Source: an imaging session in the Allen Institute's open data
# One familiar picture in eight switches on a patch of VIP cells

For much of this hour, nine inhibitory neurons in a mouse's primary visual cortex were nearly silent. Now and then, with the mouse sitting still, they became active together for several seconds. The episodes look like private stirrings of arousal, but most had a cause on the screen. One of eight well-learned photographs was being repeated, and it raised these cells about as much as running did.

They barely responded to its first appearance. Their calcium signal built up over about five flashes and collapsed when another picture took over. One reading is that the patch of cortex sits under a brake that each picture applies with a different force. Much of the session fits that idea, and some of it does not.

## The cells and the experiment

The neurons express vasoactive intestinal peptide (VIP). From other work, VIP cells mainly inhibit somatostatin cells, which in turn inhibit the excitatory pyramidal cells, so VIP activity tends to free the local circuit from inhibition. Somatostatin cells inhibit VIP cells in return, and the two classes prefer opposite stimuli: VIP cells favour weak contrast and are suppressed by strong contrast (Millman and colleagues, eLife, 2020). Running excites VIP cells through acetylcholine from the basal forebrain (Fu and colleagues, 2014). In mice trained on the task used here, familiar pictures suppress VIP cells, and their activity ramps up when an expected picture is left out (Garrett and colleagues, eLife, 2020).

The mouse, a female aged 168 days, had been trained to lick for water when a repeating picture changed. She had met these eight pictures in 36 earlier sessions. This was her first passive session with them: the spout was withdrawn, and she was free to run on a disc. Pictures flashed for a quarter of a second every three quarters of a second, in blocks of typically 12 repeats. The hour held 352 changes of picture and 182 omitted flashes. Five minutes of blank grey screen came before and after, and a 30-second film played ten times at the end.

Calcium imaging followed nine VIP cells in primary visual cortex (V1), 152 micrometres deep, and six in the neighbouring lateromedial area (LM), 223 micrometres deep. A seventh LM signal was too faint to interpret, and an apparent instrument flicker had to be removed from about a fifth of the frames. Activity is given as height above each cell's quiet level, in standard deviations (s.d.) of that cell's own signal. One s.d. is typically a brightening of about 23%. Pictures go by their catalogue numbers. Error bars and bands in the figures are standard errors.

## 1. One picture does as much as running

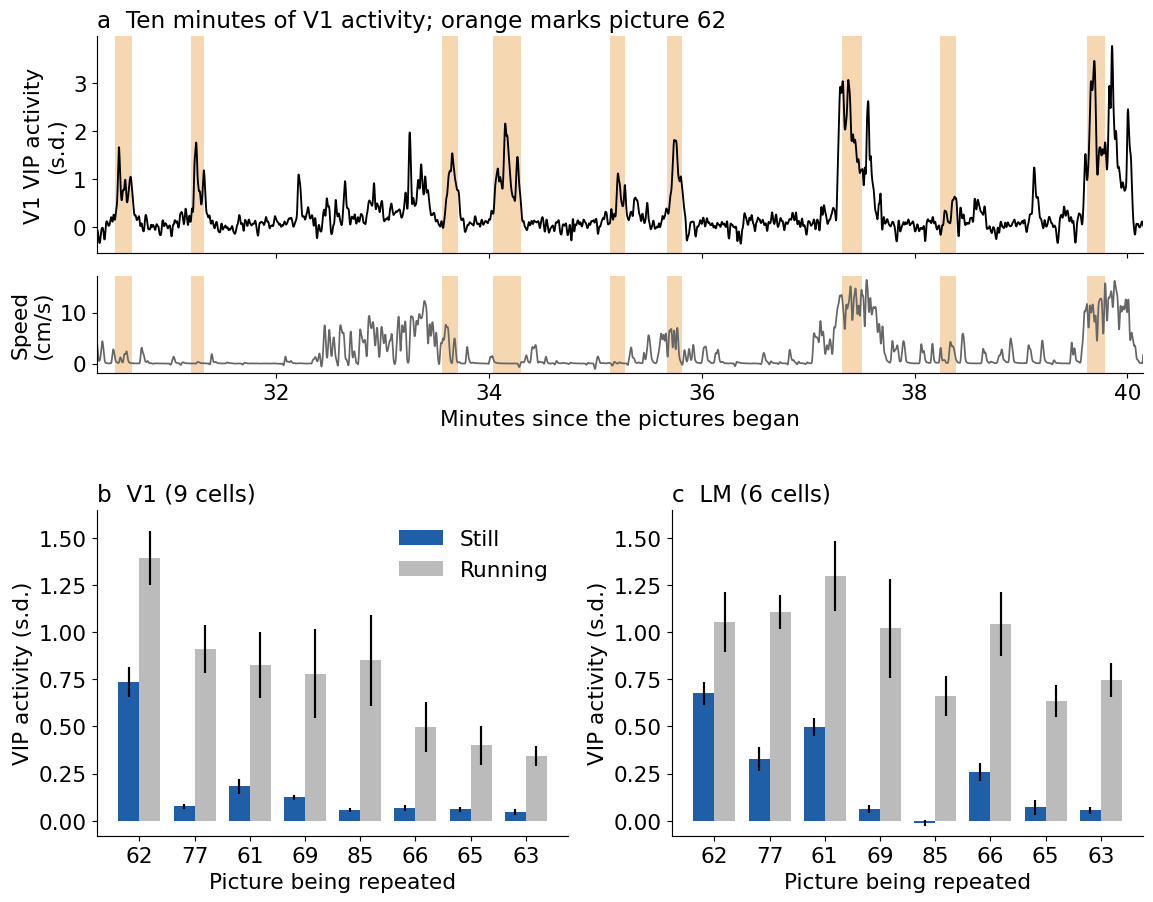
All nine V1 cells were most active during picture 62. Most preferred it in the first half hour taken alone, and all nine in the second. With the mouse still, they averaged 0.74 s.d. during this picture and 0.09 during the other seven. Steady running during those other pictures brought them to 0.67. Running and picture 62 together gave 1.39, close to the sum of the two effects.

Of 26 large V1 bursts in the still mouse, 17 fell within picture 62, which occupied only 12% of that time. Five more followed omissions. The picture did not work by rousing the animal, since running speed, pupil size and eye position did not differ between pictures. The glow of the surrounding tissue changed by only about 0.05 s.d., so the signal belongs to the cell bodies.

The LM cells were less exclusive. At rest they reached 0.68 s.d. for picture 62, but also 0.50, 0.33 and 0.26 for pictures 61, 77 and 66. Across both areas, 14 of the 15 cells distinguished the pictures better than chance. Together they identified the picture in 40% of held-out blocks, against 12.5% by guessing, and recognised picture 62 in 82% of its blocks.

A preference shared by all nine neighbours points to a shared input. They view roughly the same part of the screen, and one guess is that picture 62 has little contrast there and so recruits few somatostatin cells. The photographs were not available to check this. If the guess is right, a patch of V1 that views another part of the screen should favour another picture.

## 2. Activity rises slowly and falls quickly

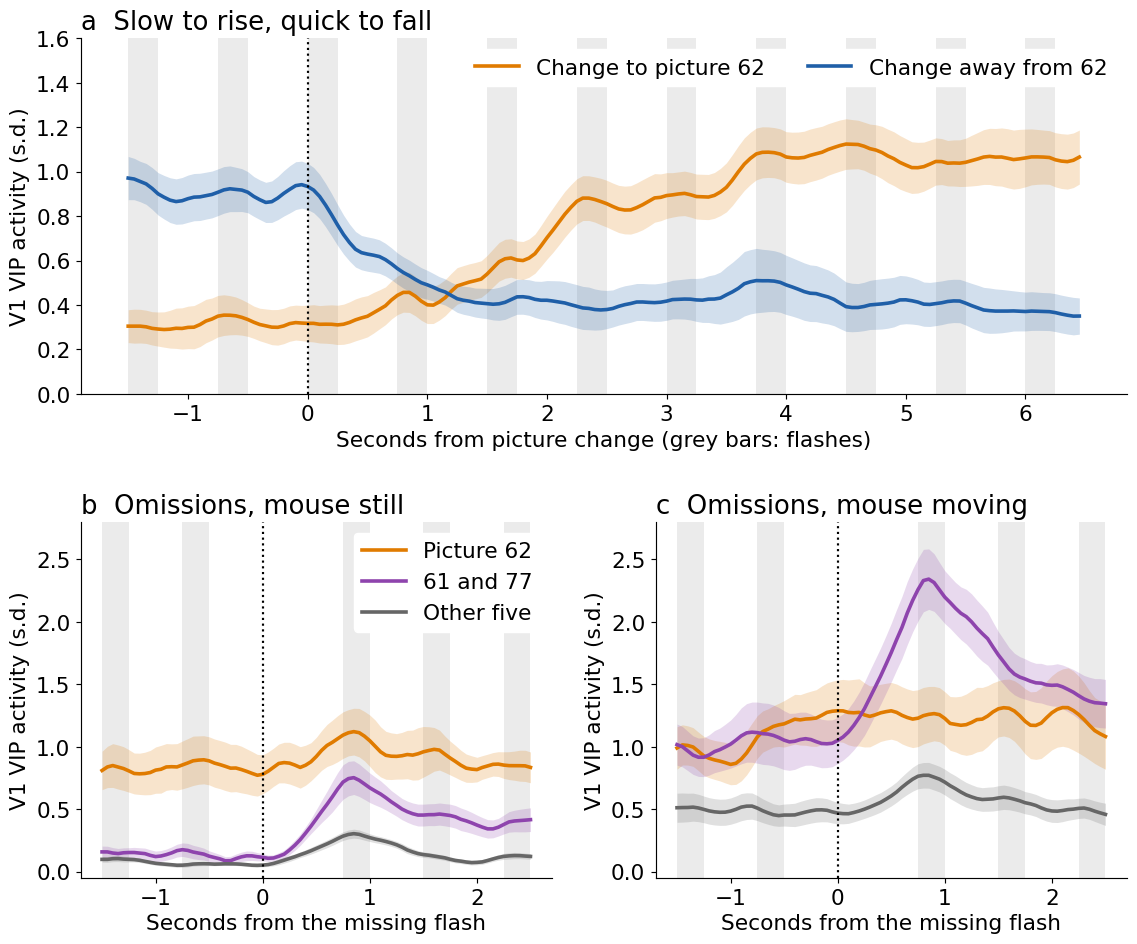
The first flash of picture 62 did little to the V1 cells, adding 0.04 s.d., which is within noise. Activity reached half its final height after about 2 seconds (95% interval, 1.6 to 2.8) and levelled off around the fifth or sixth flash. It was higher on flashes five to seven than on the first in 39 of 43 blocks. The signal grew with repetition, where most visual responses shrink.

When another picture replaced 62, activity fell halfway in about half a second. Every one of the nine cells fell faster than it rose. This need not all belong to the circuit, because calcium lingers and the indicator does not brighten in proportion to firing (PLoS Computational Biology, 2020; PMC7518847). If calcium cleared over about 1.5 seconds and brightness grew as its square, firing that switched on and off at once would give both half-times.

Picture changes as such did not excite the cells. Averaged over all 15 cells and all changes, the event that used to earn water lowered activity by 0.03 s.d. Within the flash cycle, the average activity in both areas peaked just as each picture appeared and then dipped, as expected if pictures suppress the cells.

If the firing itself builds up, one candidate mechanism is inhibition that engages within one flash and wears off over seconds. Mutual inhibition could sharpen the recovery: once VIP cells begin to fire, they quieten the somatostatin cells that were holding them down. Slowly strengthening excitation from picture 62 could give a similar rise, and neither input was recorded.

## 3. The response to a missing picture depends on the picture

Fourteen of the 15 cells ramped up when a flash was omitted, by 0.28 s.d. in V1 and 0.30 in LM, until the next flash cut them off. The ramp therefore needs no task and no reward. It did not need running either: in V1 it was 0.26 s.d. at rest and 0.32 on the move.

Its size was far from uniform (panels b and c above). Over all omissions, the V1 ramp was 0.61 s.d. when picture 61 or 77 was being repeated, 0.19 for five other pictures, and about 0.1, within noise, for picture 62. A spread this large among the eight pictures is unlikely by chance (p = 0.0003). Pictures 61 and 77 led in the first half hour, and held their lead in the second, at 0.68 against 0.19 for the rest. The LM cells also ramped most for those two, chiefly at rest.

A graded brake could produce this order. Picture 62 would barely apply it, leaving little to release. Pictures 61 and 77 would apply it moderately, so that one missed flash lets the cells escape. The other five would press hard enough to outlast the gap.

A larger analysis of this experiment described the VIP omission signal as a general surprise that carries no information about the picture (iScience, 2025; PMC11787536). In this small patch it does carry some. That need not mean the cells predict a particular picture, since an after-effect of the last flash would be enough. Another study found similar ramps in untrained mice given irregular stimuli, and attributed them to recovery from the preceding stimulus (Science Advances, 2026; PMC13496207).

Three results limit the brake account. First, the pattern in V1 depended on movement. At rest the differences were smaller and less reliable: picture 62 yielded a ramp of 0.25 s.d. and ended the gap highest, at 1.0 against 0.55 for pictures 61 and 77. On the move those two tended to overshoot it, at 2.0 against 1.3, which simple release would not predict. Second, picture 62 is not equivalent to a blank: its first flash raised activity much less than a true gap did. Third, the cells should escape into picture 62 sooner after picture 61 or 77 than after the others. They leaned that way, but not reliably (p = 0.13).

## 4. The V1 cells become easier to switch on as the hour passes

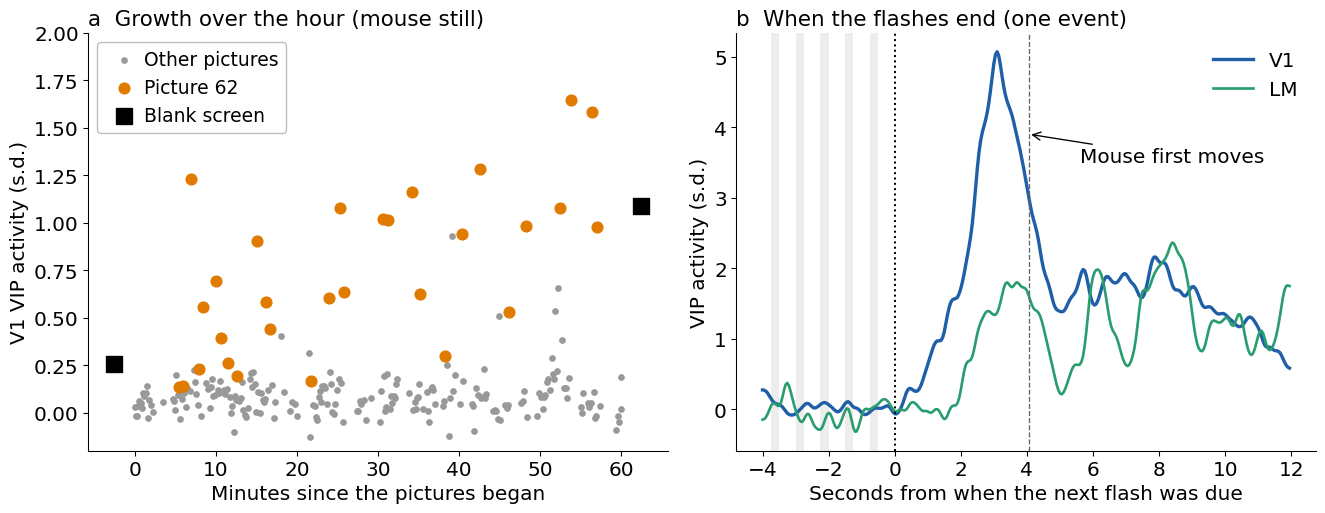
In the still mouse, V1 activity during picture 62 more than doubled, from 0.48 s.d. in the first 20 minutes to 0.73 in the second and 1.13 in the last (p = 0.0005 for the trend). Activity during the other pictures stayed on the floor, moving from 0.08 to 0.10. The blank screen showed similar growth, with 0.25 s.d. before the pictures and 1.09 after them, although this halved over the closing five minutes. The resting omission ramp also doubled, from 0.18 to 0.39.

A drift in focus is the obvious rival, and resting brightness did shift over the hour, upward in seven V1 cells and downward in two. But the trend was upward in all nine, and it survived allowing for brightness. Average activity during running did not grow, standing at 0.75 s.d. early and 0.73 late. The resting pupil widened somewhat over the hour, yet the two blank periods still differed more than fourfold at equal pupil size. The LM cells changed differently. Their activity during picture 62 was flat and their activity during running fell by about 40%, although their omission ramp and blank-screen activity did rise.

When the flashes stopped for good, V1 activity kept climbing well past the length of an omission and peaked at 5.1 s.d. after 3.1 seconds, carried mainly by four cells. The mouse was still, and she moved and widened her pupil only about a second after the peak. This was a single event, and bursts of similar size recurred later on the blank screen, so it only hints that an ordinary omission shows the foot of a much longer rise.

One guess is that an hour of suppression makes the cells more excitable, or wears down the synapses that inhibit them. The change would stay hidden while strong pictures hold the cells down and appear whenever the pressure lifts. A slow change in brain state that the pupil misses could do the same.

## 5. The cells follow running late and do not foretell it

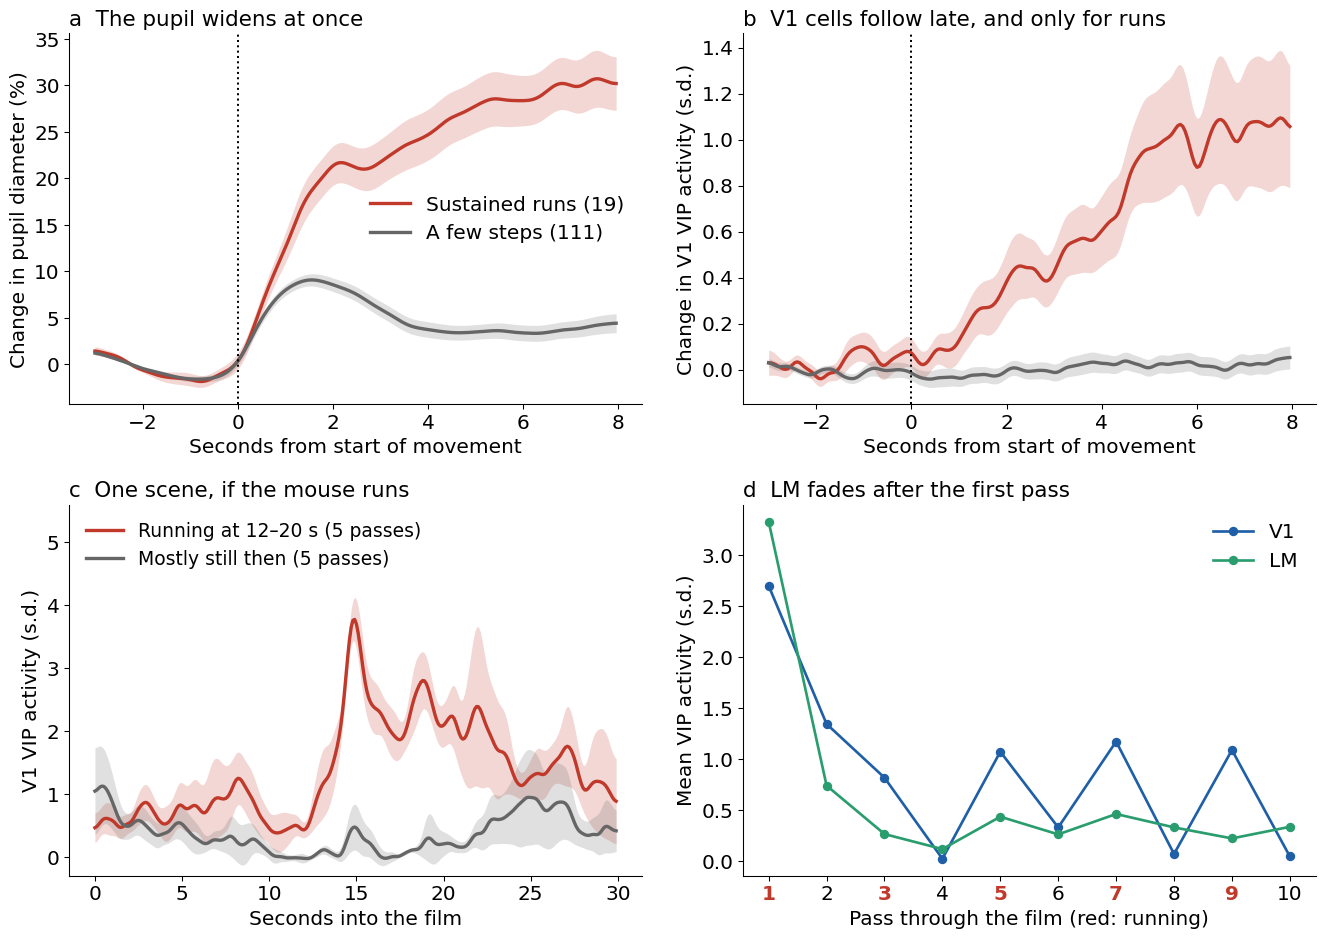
The mouse ran for 27% of the picture hour, and 14 of the 15 cells were more active when she did. Running and pupil size together predicted 38% of the variation in average V1 activity in held-out stretches, and 39% in LM. Adding the picture raised these to 50% and 48%. Over the whole hour, then, behavioural state was the larger influence.

The cells gave no warning of movement. In the second before 130 starts from rest, their activity changed by 0.01 ± 0.02 s.d. In the 19 starts that became sustained runs, speed reached half its plateau in 0.35 seconds and the pupil in 1.2 seconds, while VIP activity took about 3.2 seconds in both areas. Once up, it stayed raised through half a minute of running.

The other 111 starts were only a few steps. They widened the pupil by 8% but left the V1 cells unmoved, at −0.01 ± 0.03 s.d. The LM cells did register them, with a small rise of 0.12 ± 0.03. The V1 cells also showed no response to 97 rapid eye movements made at rest.

The V1 signal therefore reports sustained running and misses brief arousals. In other work, quick pupil dilations accompany bursts in noradrenaline fibres, while the long dilations of running accompany sustained activity in acetylcholine fibres (Reimer and colleagues, Nature Communications, 2016). The V1 cells behave as if they follow the second signal. It may also be that any drive needs seconds to overcome suppression renewed by every flash, or to build up enough calcium to be seen.

## 6. Cells that share a picture preference differ in what else moves them

No cell was indifferent to everything shown. The one V1 cell without an omission ramp still preferred picture 62, and the one LM cell without a picture preference still ramped.

Their ties to behaviour varied much more. Among the V1 cells, correlation with running ranged from 0.10 to 0.79. The two cells that nearly ignored running were the most active on the closing blank screen, at 2.6 and 1.9 s.d. in the still mouse. The cell most tightly tied to running stayed below 0.3 there. It seems to need the drive that comes with locomotion, whereas the other two need only the pictures to stop.

A plausible arrangement is a visual brake common to the whole patch, combined with a sensitivity to neuromodulators that differs from cell to cell. Nine cells are too few to say whether these are distinct subtypes or the ends of a continuum.

## 7. In the film, running brings out one scene in V1, while LM favours the first pass

The mouse happened to run through the middle of the film on five of its ten passes (panel c above). On all five, V1 activity showed a peak between 14.7 and 15.2 seconds in, although on the first a larger one followed. It averaged 2.5 s.d. over the stretch from 14 to 20 seconds, against 0.17 on the five passes when she was mostly still. Running alone was not enough: a few seconds earlier, at the same speed, activity was only 0.46. A smaller peak appeared once during a pause between runs, with the pupil still wide, so arousal may matter more than the steps themselves.

Scene and behavioural state thus acted together, unlike picture 62 and running, which simply added. A threshold could reconcile the two. If the film suppresses the cells more than picture 62 does, even its most permissive scene would need the extra push that comes with running. That scene might also contain the faint motion that VIP cells are known to favour.

The LM cells did something else (panel d). They averaged 3.3 s.d. on the day's first pass, 0.74 on the second, and below 0.5 on every pass after that, even when the mouse ran faster than she had on the first. Two usually quiet LM cells gave their largest signals of the session about seven seconds into that first pass. V1 was also most active on the first pass, at 2.7 s.d., but it kept about 1.0 on later running passes, where LM kept 0.35.

Novel pictures are known to excite VIP cells. The film routinely closes these sessions and was probably not new to her, but it may have been fresh after an hour of the same eight photographs. It also followed five minutes of blank screen, and recovery from adaptation would look much the same.

## What this patch of cortex appears to do

In this one mouse, VIP activity reflected which picture was repeating, whether running had been sustained, and how long the session had lasted. If these cells disinhibit their neighbours as VIP cells do elsewhere, a resting patch of V1 would have its gain raised during particular pictures and held low during others, with no change visible in the pupil.

The dependence on the picture and its timing were measured many times over, though the indicator may supply some of the slowness. The somatostatin brake is an inference, since no other cell type was recorded. The differences between V1 and LM rest on one small field in each, and could reflect depth or position in the visual field as much as area.

